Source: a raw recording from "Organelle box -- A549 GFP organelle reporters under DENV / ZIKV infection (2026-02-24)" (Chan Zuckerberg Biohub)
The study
Live A549 human lung adenocarcinoma cells, each well carrying one GFP-tagged organelle marker, were imaged in 3D every 6 h on a spinning-disk confocal in two uninfected wells, one Dengue-virus well and one Zika-virus well per marker.

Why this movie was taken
It is one of 17 uninfected control fields for this marker (wells A4 and B4; this one is B4), for comparison with 9 Dengue and 9 Zika fields. Nobody chose it for what it shows, and it may be uneventful. Left panel: GFP-tagged ATG101, a marker for autophagosome formation sites, as a maximum projection that may not span the full cell depth, reduced in size, gamma 0.7, bright parts can saturate. Right panel: label-free phase of the same field, one plane. There are only 4 frames, at 0, 6, 12 and 18 h after the first; cells can move, divide or detach unseen between them. 0.352 µm per pixel. Contrast is fixed across movies; bleaching, drift and focus are uncorrected. Virtual-stain nucleus and membrane channels are not shown. Fields of one well may overlap and are not independent replicates.

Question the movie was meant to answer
In uninfected cells, what do the ATG101 signal and the cells' number, shape and arrangement look like over 18 h, and does anything change?

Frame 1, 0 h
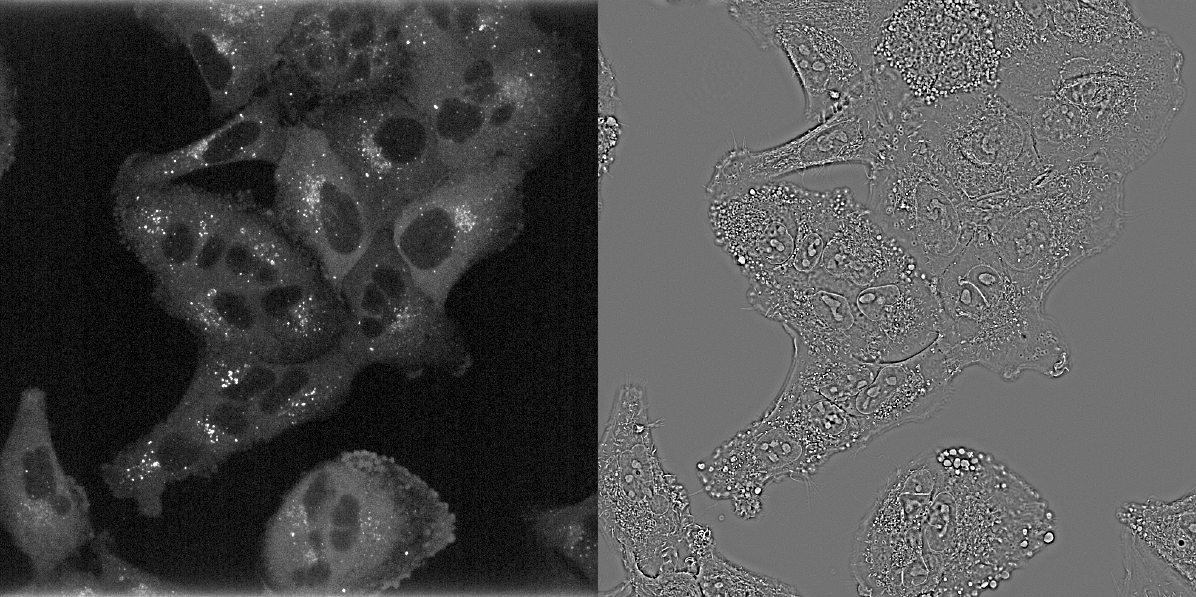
These A549 lung carcinoma cells carry GFP-tagged ATG101, which pairs with ATG13 in the ULK1 complex alongside ULK1 and FIP200. In fed cells, other work shows mTORC1 restrains this complex and leaves much of it in the cytosol. When autophagy is triggered, it gathers on ER-associated membranes and helps start a phagophore; its partner ATG13 stays at such a site for only about 3 min in other cells (PMC7138195). Six-hour sampling therefore compares standing populations of puncta and cannot follow individual ones. This uninfected field shows how much ATG101 clustering, cell movement and death occur without Dengue or Zika virus.

At the start, most ATG101 is diffuse in the cytoplasm and weak in nuclei, with puncta concentrated beside the nuclei in many cells. That fits basal autophagy initiation, but puncta alone do not measure flux; some could be tag aggregates or autofluorescent lysosomal material.

The cells form a cohesive, spread island beside open substrate, with a few separate neighbours; together they cover roughly half the field. Several cells contain multiple or lobed nuclear profiles, probably reflecting this line's unstable divisions. Rounded blebs stud some margins, including that of a large separate body, where they contain diffuse ATG101. This body holds three groups of nuclear profiles, so it may be more than one cell. At the island's top, another body is covered in vesicle-like bodies over many small dark compartments, so it may be stressed or dying, though its outcome is still open.

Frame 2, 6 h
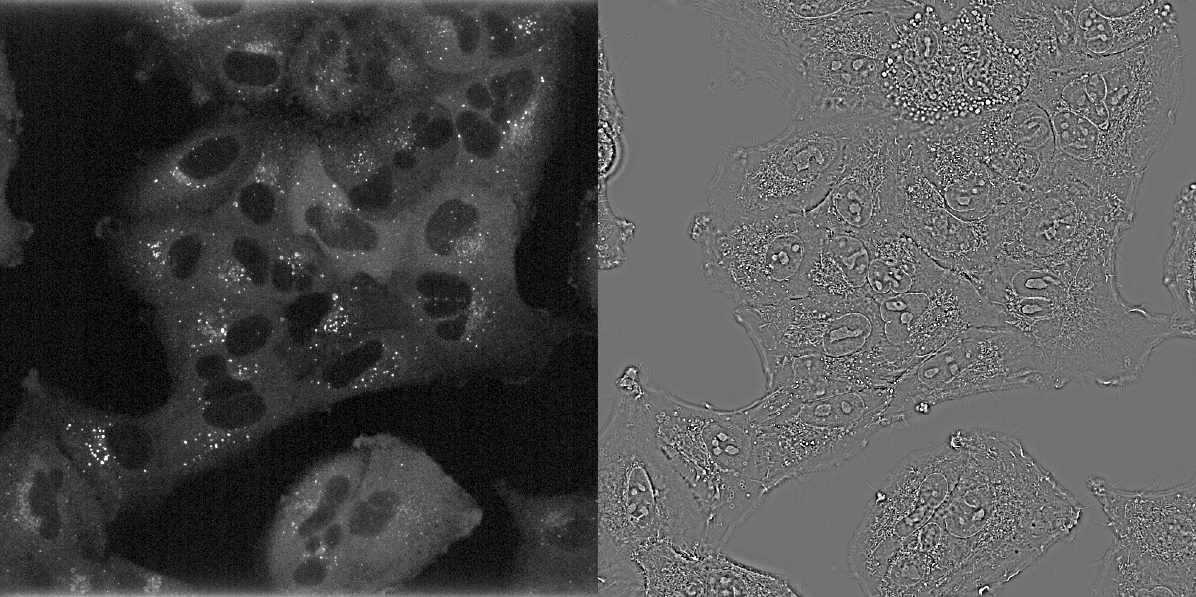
The cells have spread and knitted together, and cover about 60% of the field instead of about half, while ATG101 clustering stays at a similar basal level. The slit near the island's upper left has closed, its lower-left tip now meets the neighbouring cells, and cells on the opposite side have pushed thin lamellae onto open substrate. Actin-driven protrusion and renewed cell-cell contact probably drive this.

Most marginal blebs are gone, including those on the large separate body, so they were not a sign of inevitable death. They may have been resorbed as cells flattened, or shed. A seam now divides that body, and the same three groups of nuclear profiles lie in it as before. It is therefore probably adjoining cells whose border has become visible, more likely than a division in the gap.

ATG101 puncta still gather beside nuclei, and some lie in cytoplasmic grooves between nuclear lobes. The number of bright puncta is almost unchanged, so their density over the spreading cells falls slightly; individual cells differ, but no field-wide induction is evident. The vesicle-covered body at the top remains attached and has spread a little. At least two intact nuclei now show through its coat, so it may be two cells or one multinucleate cell, and rapid death is unlikely.

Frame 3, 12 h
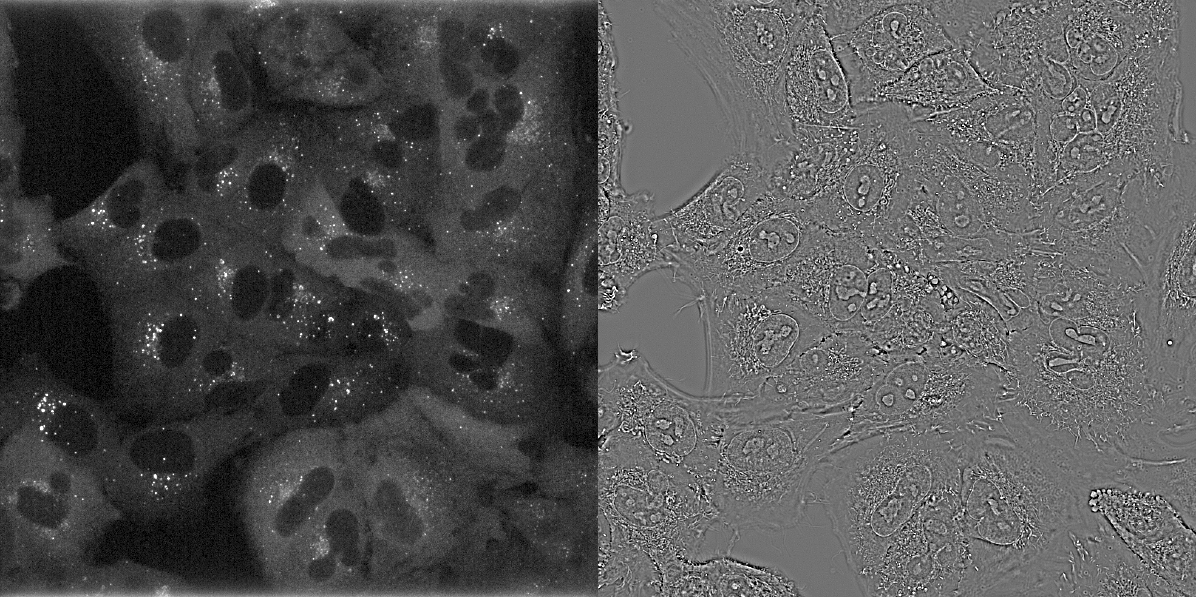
The cells have joined into a nearly continuous sheet that covers about four fifths of the field. The large pair and the island have spread thin lamellae into the strip between them and now meet or overlap; the pair's lamellae still carry more diffuse ATG101 than the island's cytoplasm. On the opposite side, the island has reached its neighbours, leaving two open pockets, and a third gap remains beside the pair. Smooth concave edges around the pockets suggest contractile actin cables strung between adhesions; in other epithelia, concave edges favour such purse-string movement (PMC12527913). Spreading and migration explain most of this; division may contribute, but no mitotic cell is visible.

ATG101 puncta remain clustered beside nuclei, including the multilobed one, with the same cell-to-cell variation. Crowding has therefore not triggered obvious field-wide autophagy initiation, although flux remains unknown.

Where the vesicle-covered body lay, two abutting cells now have sharp borders, nuclei and sparse ATG101 puncta. They are probably the same material with its coat lost, which favours recovery over death, although other cells may have moved in. Blebbing has not ended elsewhere: a spindle-shaped cell near the pair, at the field's edge, is raised and blebbed at its tip. A row of refractile bodies also lies along a cell border mid-sheet, near cytoplasm with bright puncta, possibly local stress or shed material.

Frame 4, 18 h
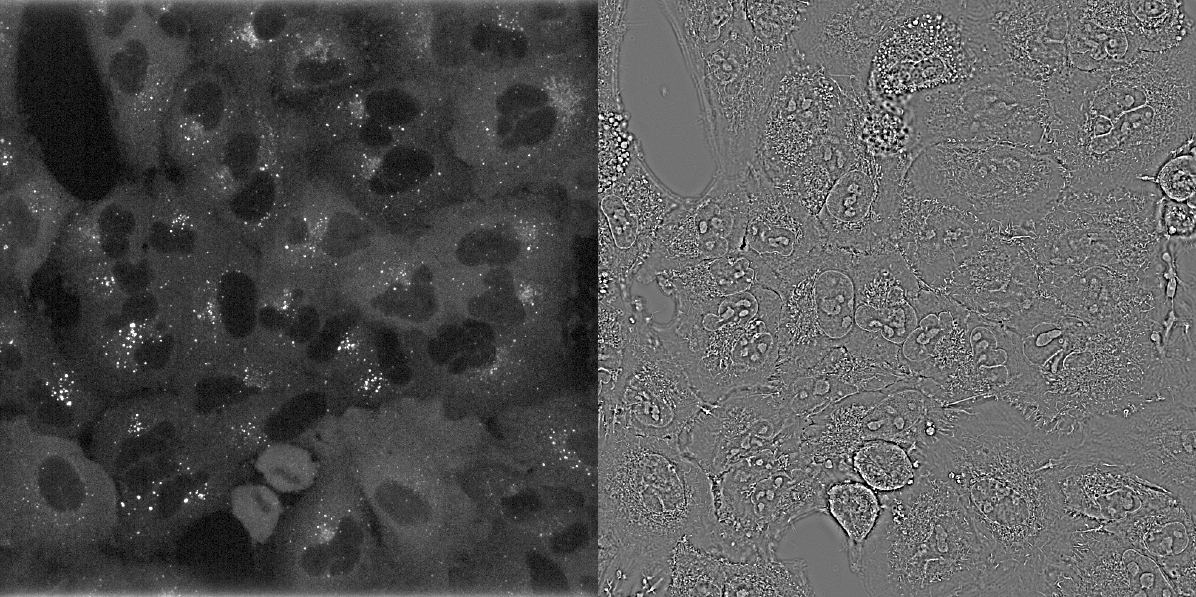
The sheet keeps closing, to about 90% of the field, and this frame gives the first good evidence of division. Two rounded cells sit side by side beside the lower gap, each with a dark bar 8–10 µm long in bright, diffuse ATG101. The bars lie across the line joining the cells, fitting condensed chromatin in sister cells late in mitosis. The pair's left-hand cell, with its elongated nucleus, is no longer at that place and is the probable parent. Its ATG101 was already high, so rounding and inheritance can explain the brightness. The sisters hold only a few faint puncta, although one flat interphase neighbour also has few bright ones. Whether mitosis suppresses initiation (PMC7138195) or maintains autophagy (PMC7282624) is disputed, and blur could hide puncta.

Neighbouring cells have advanced over most of the lower-left pocket and narrowed the upper one and the lower gap. At the right margin the sheet has instead pulled back: where a flat nucleated cell lay, there is now open substrate and a beaded strand, with two rounded bodies next to it. They have no matching rounded GFP signal, so dividing, dying and out-of-plane cells cannot be distinguished.

Elsewhere ATG101 stays clustered beside nuclei; a few cells have larger or more scattered puncta, but there is no field-wide induction. At the top, a smaller vesicle-covered cell has one nucleus with ATG101 puncta beside it, next to a clump without nucleus or matching ATG101, possibly shed material. This may be renewed blebbing in one of the two cells there. The mid-sheet refractile row and the spindle cell's blebs have disappeared, which suggests that such disturbances are often transient.

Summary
ATG101 works with ULK1, ATG13 and FIP200 to start autophagosomes. Other work shows that fed cells keep much of this complex dispersed and that stimulation gathers it at ER-associated sites. Here ATG101 stayed mainly diffuse in the cytoplasm and weaker in nuclei, with puncta beside many nuclei in all four frames. This fits basal initiation, but it does not measure autophagic flux, and some puncta may be aggregates or autofluorescent lysosomes.

The larger change was in the epithelial sheet. At 0 h the cells formed an island with blebbed margins and a few separate neighbours. By 6 h most blebs had gone, an internal slit had closed and lamellae were spreading. By 12 h the island had met its neighbours, leaving three gaps, and by 18 h the sheet was nearly closed, although it had pulled back locally at the right margin. Spreading and migration, probably actin-driven, explain much of this. Cell entry and division may contribute: a rounded pair at 18 h looks like late-mitotic sisters.

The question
The movie answers this partly. All four frames show perinuclear ATG101 puncta that vary between cells, without field-wide induction. The count of bright puncta rose by about a third while cell-covered area rose from about 52% to 90% of the field. Puncta per covered area therefore fell by about a quarter, from roughly 27 to 20 per 1,000 µm². Two other uninfected fields, one from each control well, fell by about a third, so this is ordinary control behaviour. Thin, puncta-poor spreading could explain it, but fewer initiation sites cannot be excluded. Typical diffuse brightness barely changed, so strong bleaching is unlikely. Cells clearly change from a blebbed island (0 h) to a flatter, nearly confluent sheet (12 and 18 h). More nuclei occupy the field by the end, but lobed nuclei and cells crossing its edges prevent a reliable cell count or division rate. No widespread death is evident. One field cannot represent all controls or show what infection changes.

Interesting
1. The probable late-mitotic pair at 18 h has bright, diffuse ATG101 and only a few faint puncta. A similar pair appears in the other control well. Initiation may be restrained in mitosis (PMC7138195), but another study reports that mitotic phosphorylation of ULK1 and ATG13 promotes autophagy, even though both are diffuse in mitotic cells (PMC7282624). Confidence is fairly high for division and low for puncta loss, because rounding and blur could hide them and an interphase neighbour is also poor in bright puncta. Minute-scale 3D imaging with a DNA dye and FIP200 co-labelling would test this.

2. ATG101 puncta gather beside nuclei, including in grooves of lobed ones. Initiation sites may follow ER or the microtubule centre, or the nucleus may simply leave little other thick cytoplasm. Confidence is high for the position and low for the cause. Volume-normalised mapping with ER and centrosome markers, plus nocodazole, would help.

3. A vesicle-covered body with at least two nuclei by 6 h lies at the top at 0 and 6 h. Two smooth, abutting cells lie there at 12 h, and at 18 h one smaller coated cell sits beside a nucleus-free clump. This could be reversible blebbing with shedding, slow death or different cells. Confidence is low. Continuous tracking with annexin V and a membrane-permeability dye would distinguish them.

